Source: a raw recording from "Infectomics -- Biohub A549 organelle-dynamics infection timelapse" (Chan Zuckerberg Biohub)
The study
Live A549 human lung adenocarcinoma cells carrying a fluorescent organelle reporter are imaged over time on Mantis, a combined label-free and light-sheet microscope, uninfected or after Zika or Dengue virus (each MOI 5). With this marker there are 12 uninfected, 6 Zika and 12 Dengue fields.

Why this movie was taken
It is one Zika field (well B2) of a collection made to follow organelles during infection; it was not chosen for what it shows and may be uneventful. Top: fluorescence, green = G3BP1, a cytosolic protein that gathers in stress granules. A viral sensor (magenta) is listed, but this well shows only background there, so its cells appear to lack it; no channel reports which cells are infected. Bottom: label-free phase of the same field, one plane. 22 frames, 27.8 min apart, from 5 to 14.73 h after infection (taking the archive's time as that of the first frame); 0.190 µm per pixel. Fluorescence is a projection that may not span the full cell depth, shown at gamma 0.7 and fixed contrast; the brightest parts can saturate. Bleaching, drift and focus are uncorrected. Fields of one well may overlap.

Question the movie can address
How do G3BP1 distribution and cell appearance behave over these hours after Zika virus was added, and does anything change?

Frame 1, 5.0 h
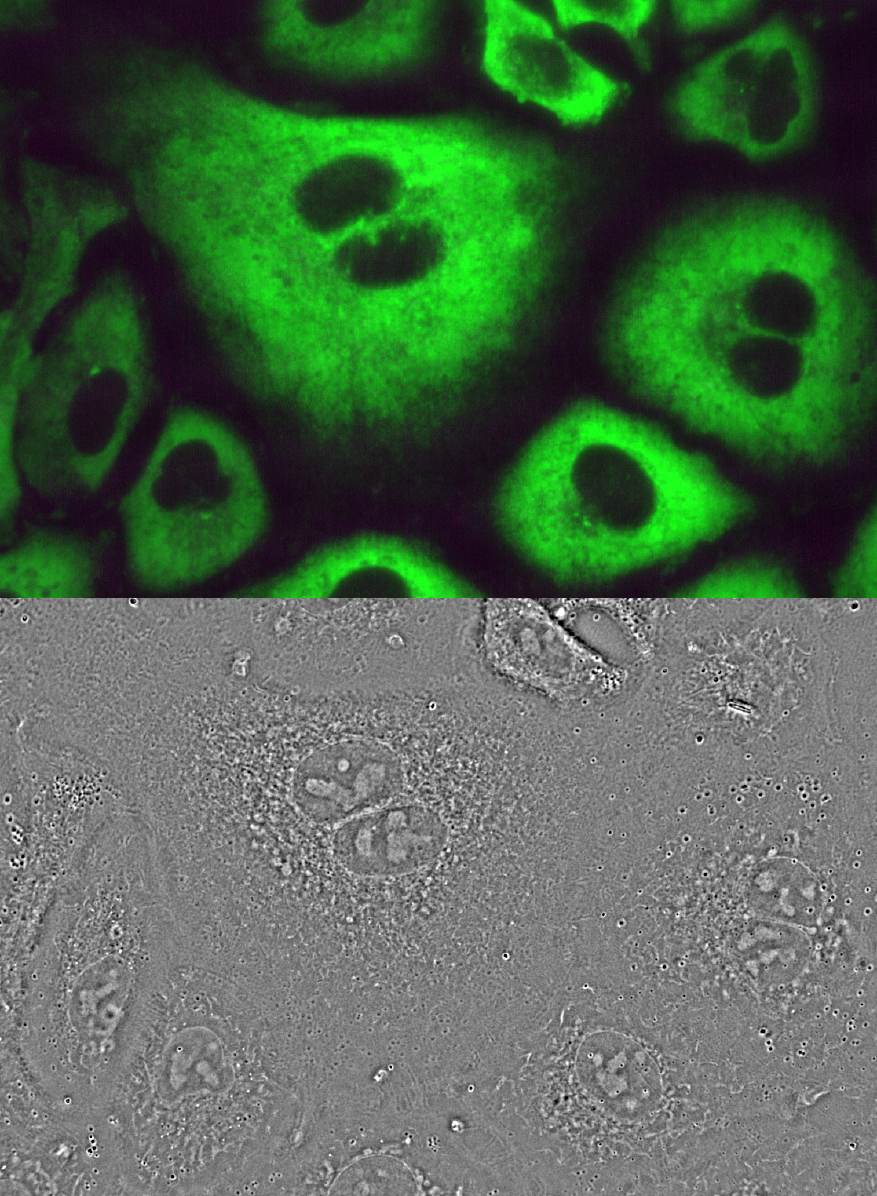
These A549 lung epithelial cells are holding G3BP1 in its resting, dispersed state 5 h after Zika virus was added. G3BP1 is a cytosolic RNA-binding protein. When stress stalls translation initiation, for example after the kinase PKR senses double-stranded RNA and eIF2α is phosphorylated, ribosome-free mRNA accumulates and G3BP1 condenses with it into stress granules. Zika replicates its RNA on remodelled ER membranes, which could trigger this response, but in other work the virus often blocks granule assembly and uses G3BP1 for its own replication. The movie therefore probes whether granules form, stay absent or come and go, although nothing marks which cells are infected.

Here G3BP1 fills the cytoplasm smoothly and is excluded from the nuclei, with reporter level differing between cells. A few tiny puncta sit beside some nuclei, as in the bright cell in the close-up; they are too few and small to be called a stress-granule response, and could be small condensates or reporter in vesicles. The phase image shows well-spread cells with intact nuclear outlines, prominent nucleoli and granular organelles crowded around the nuclei. Two large cells are binucleate, probably from earlier failed cytokinesis. No cell shows clear cytopathic damage.

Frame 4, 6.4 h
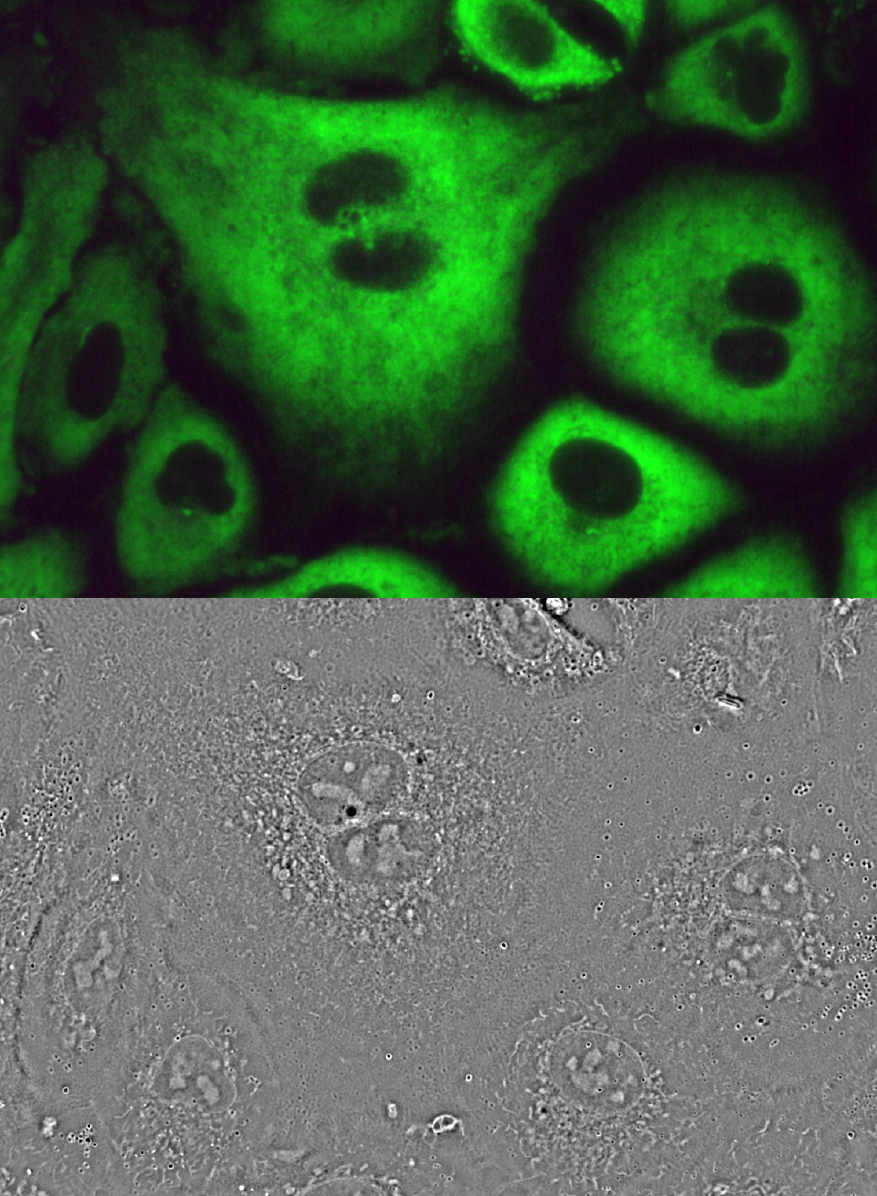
The cells keep G3BP1 dispersed through 6.4 h, so no stress-granule response has begun in this field. That fits untriggered translation arrest, viral suppression of granule assembly, or cells that are not infected, and the movie cannot separate these. The bright single-nucleus cell keeps only a few puncta, which stay clustered in one pocket beside its nucleus. Stress granules usually scatter through the cytoplasm, so this favours reporter on or in a perinuclear compartment, perhaps near the Golgi or centrosome.

In the largest binucleate cell, small round G3BP1-free bodies with brighter rims become clear in the cleft between the nuclei from 5.5 h, and a compact dark body is visible there in phase by 5.9 h. These are probably vesicles or lipid droplets displacing cytosol; a link to Zika is unproven. The same cell reshapes its spread cytoplasm, its flank facing the round binucleate neighbour turning concave while an upper corner extends, as expected of ordinary edge motility. Nuclei and nucleoli remain intact.

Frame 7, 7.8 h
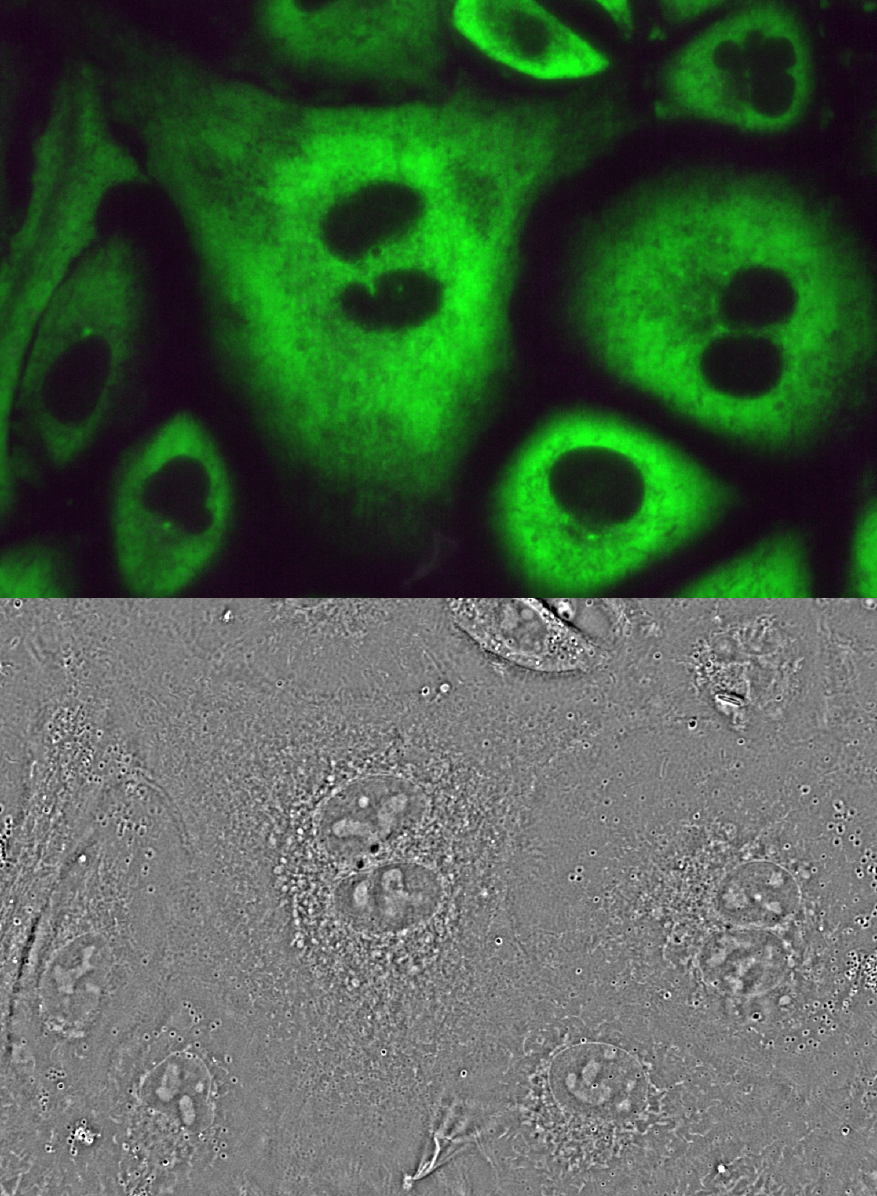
The cells still keep G3BP1 dispersed at 7.8 h, so no stress-granule response has started; what changes is shape and movement. The bright single-nucleus cell keeps its few puncta in the same perinuclear pocket, which again argues against spreading granules. In the cell at the top edge, the G3BP1-bright beads along its margin through 7.3 h match surface bulges in phase, so they are probably cytosol-filled blebs. By 7.8 h this margin is narrower and smooth, suggesting the blebs were resorbed rather than the cell dying.

A neighbour below the largest binucleate cell crawls out of view, and branched strands, perhaps retraction fibres, appear nearby. The binucleate cell spreads into the vacated space. Its lower nucleus deepens a cytoplasm-filled cleft, probably from cytoskeletal or organelle pressure. The G3BP1-free bodies between its nuclei become fewer, and the remaining ones match dark phase bodies, supporting cytosol displacement. None of this is specific to Zika.

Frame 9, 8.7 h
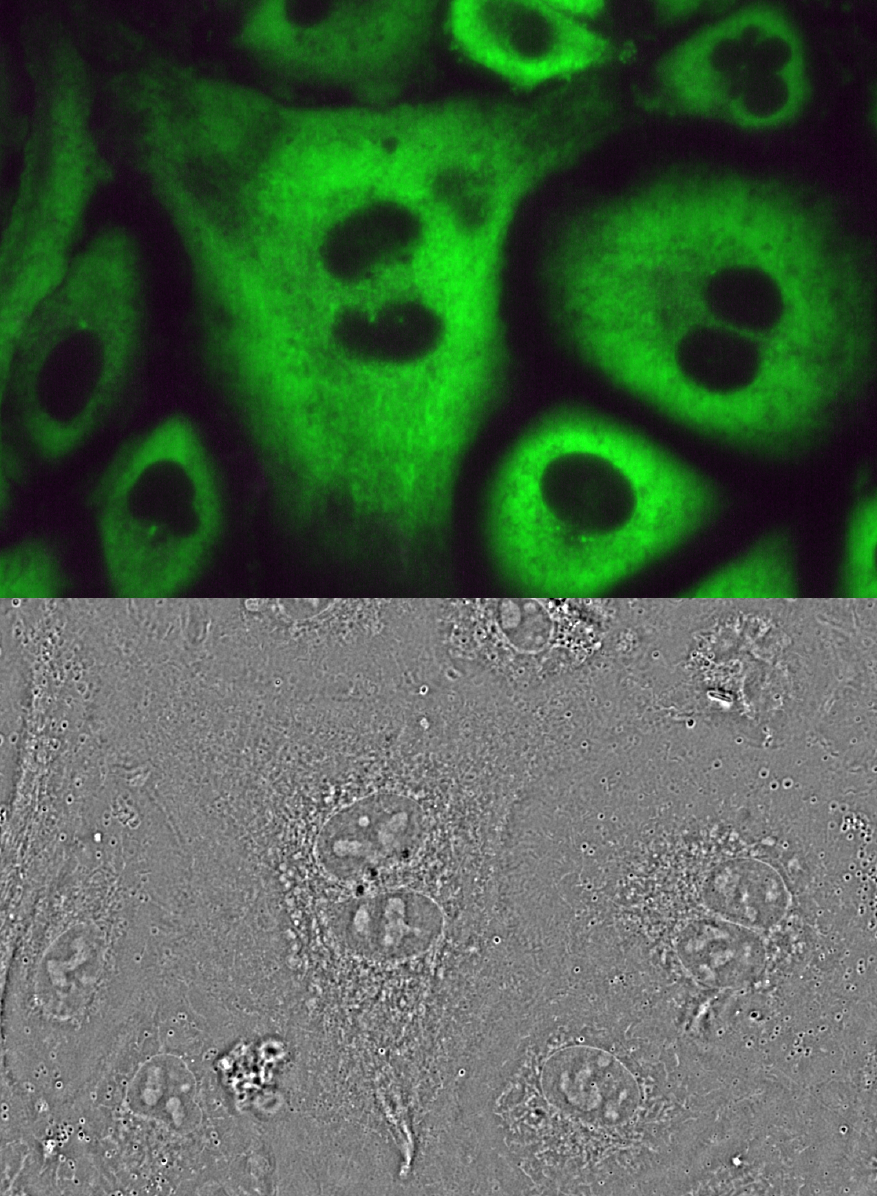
The cells still hold G3BP1 dispersed at 8.7 h, with no stress-granule response. The bright single-nucleus cell keeps its small puncta in the same pocket beside the nucleus.

The largest binucleate cell is polarising into the vacated space: its lower nucleus has moved about 9 µm that way since 7.3 h, and its granular organelles stretch from a ring around the nuclei into a column. The fan of strands there gathers into one bundle in line with this column, perhaps because the spreading cell pulls on them. Behind the nuclei, patches of cytoplasm lose G3BP1 signal, the clearest sharpening steadily beside the upper nucleus. With no matching large vacuole in the phase plane, local thinning or organelles out of that plane are likelier than G3BP1 condensing elsewhere. A separate small round G3BP1-free spot appears above the upper nucleus from 8.2 h, probably a vesicle or droplet.

The lower nucleus's cleft becomes shallower, so this deformation is reversible. The cell at the top edge loses the steep lower margin it had at 7.8–8.2 h, which fits respreading, though small beads at that margin show that some blebbing has resumed.

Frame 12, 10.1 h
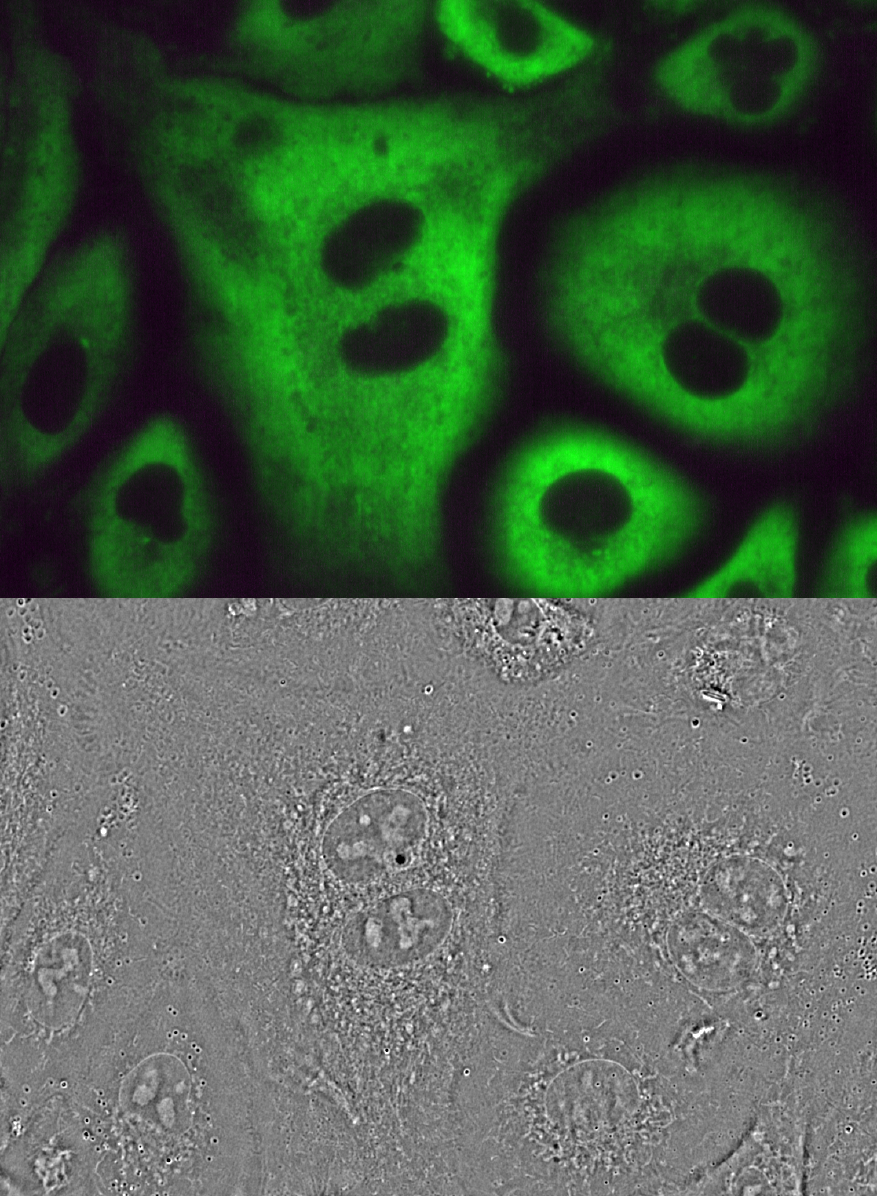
The cells still keep G3BP1 dispersed at 10.1 h, so any Zika replication here has not produced a detectable stress-granule response. The bright single-nucleus cell keeps only a few puncta in the same pocket beside its nucleus.

The largest binucleate cell keeps filling the vacated space: G3BP1 signal thickens in its once-dim leading part, and its organelles spread there. Its straight strand bundle is largely lost by 9.6 h, with shorter strands at a new angle by 10.1 h, probably as adhesions or fibres rearrange. The G3BP1-poor patch beside its upper nucleus holds until 9.6 h and fades at 10.1 h, which supports transient thinning or passing organelles. The round spot above that nucleus persists and overlies a dark phase body by 9.6 h, so an organelle or droplet probably excludes cytosol there. Its lower nucleus regains a smoother outline, so the indenting force has relaxed.

A neighbour beyond the bright cell probably rounds up to divide. At 9.2 h its flat lamella has withdrawn, leaving only a steep, dark margin with radial retraction fibres at the edge of view; by 9.6 h a cell with taut, straight edges and a nucleus has respread there. Most of its body and any sister lie out of view, so division is not proven. No cell shows cytopathic collapse.

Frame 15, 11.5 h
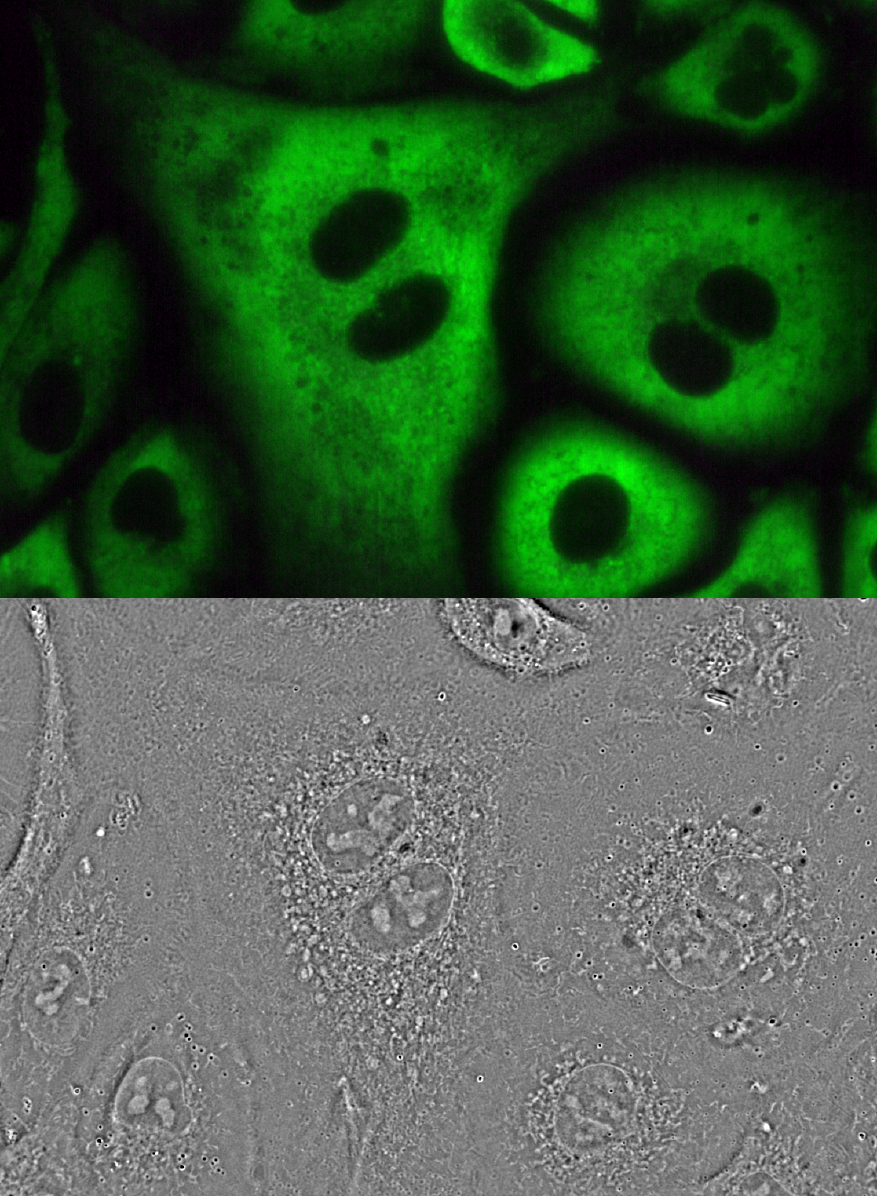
The cells still keep G3BP1 dispersed at 11.5 h, so no stress-granule response has emerged. The bright single-nucleus cell holds its puncta in the same perinuclear pocket through 11.0 h, and they are fainter by 11.5 h as its nucleus turns. Stress granules would be expected to grow or spread instead.

The round binucleate cell keeps a G3BP1-poor zone beside its nuclei, over its densest granular organelles, so crowded membranes probably displace cytosol there. This could be a normal Golgi–ER centre; a Zika replication site is only a guess. A small G3BP1-free spot nearer its margin from 11.0 h matches a dark phase body, again suggesting exclusion by a vesicle or droplet.

The largest binucleate cell shows small G3BP1-free spots in the thin cytoplasm of one upper corner from 10.6 h, probably organelles or droplets; sharper focus from that time may help reveal them. The dark body between its nuclei shrinks at 11.0 h and is visible again at 11.5 h, so it probably shifts through the phase plane. Its lower nucleus tilts to lie nearly parallel to its partner. At the left edge, a broad cell narrows from 11.0 h into a thick, taut process, probably by retracting its lamella. Motility continues without cytopathic collapse.

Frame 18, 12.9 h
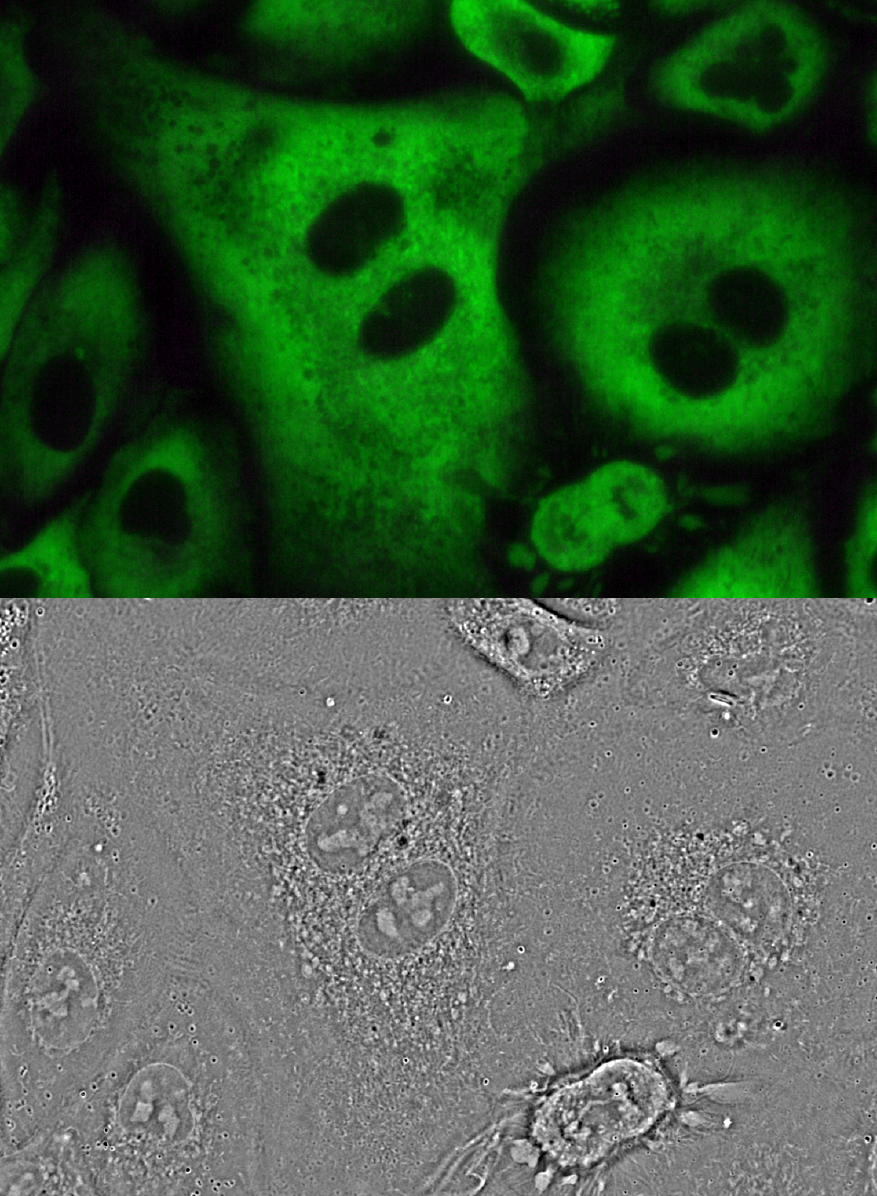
The bright single-nucleus cell divides, so it can still run mitosis nearly 13 h after virus was added, although its infection status is unknown. Its nucleus still excludes G3BP1 at 11.9 h. By 12.4 h the cell contracts, fine radial retraction fibres surround it, and G3BP1 partly fills the nuclear region, showing that the nuclear envelope has opened. By 12.9 h two separated G3BP1-poor masses, probably segregating chromosomes, lie either side of a slight waist, as in late anaphase with a furrow starting. G3BP1-containing blebs and pieces of cytoplasm at its edge probably reflect cortical contraction and retraction, not apoptosis. Its perinuclear puncta are no longer evident, and G3BP1 stays dispersed without stress granules, as in its neighbours.

The largest binucleate cell keeps the dark body between its nuclei, clearest at 12.4 h, and a second appears above its upper nucleus from 12.4 h. Its small G3BP1-free spots are now numerous in the thin upper corner. The cell at the top edge advances a corner onto this cell's opposite thin flank from 11.9 h, where the flank's G3BP1 signal steps down abruptly, probably because it is thinned or overlapped. At the left edge, the thick process thins to beaded strands as its cytoplasm withdraws.

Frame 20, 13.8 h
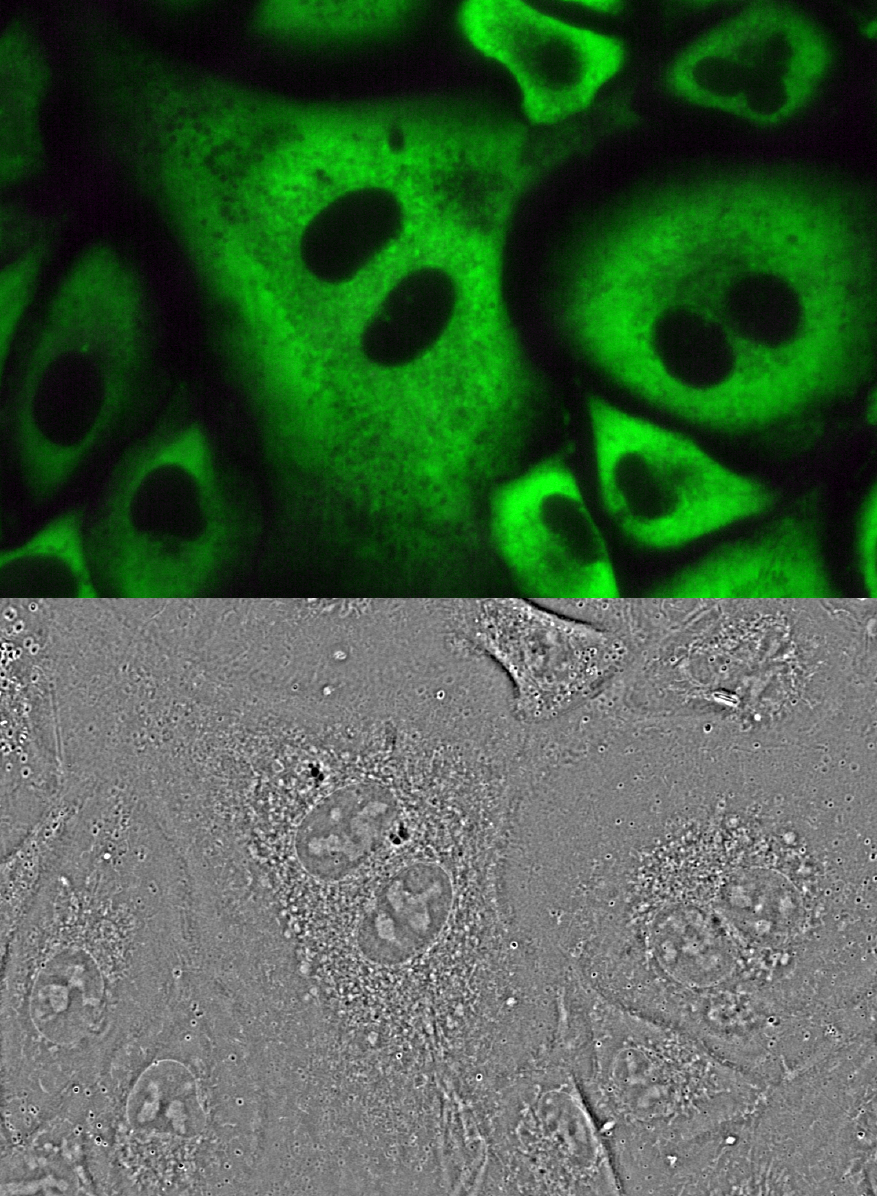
The dividing cell finishes mitosis with cytokinesis into two single-nucleus daughters, confirming that its blebs and detached-looking fragments at 12.9 h were not apoptosis. By 13.3 h a G3BP1-free gap separates the daughters, and each has flattened into an angular, spread shape, showing rapid re-adhesion. Their nuclei already exclude most G3BP1, so nuclear envelopes have resealed; one is lobed at 13.3 h and becomes a smoother oval by 13.8 h, consistent with chromatin decondensing and the nucleus expanding. Nucleoli, indistinct in phase at 13.3 h, can be seen in both nuclei by 13.8 h, as expected when rRNA transcription resumes. Whether a thin midbody bridge remains cannot be resolved.

A dimmer zone beside the nucleus in each daughter overlies granular organelles, probably membranes regathering and displacing cytosol. The daughters' bright G3BP1 is diffuse, likely reflecting compact, thick cytoplasm, and the mother's perinuclear puncta have not clearly returned.

Neighbours also lack stress granules. In the largest binucleate cell, the dark body above the upper nucleus grows into a small cluster by 13.8 h and coincides with a G3BP1-free notch, and dark bodies remain between its nuclei; these are probably vesicles or droplets gathering or moving into the phase plane.

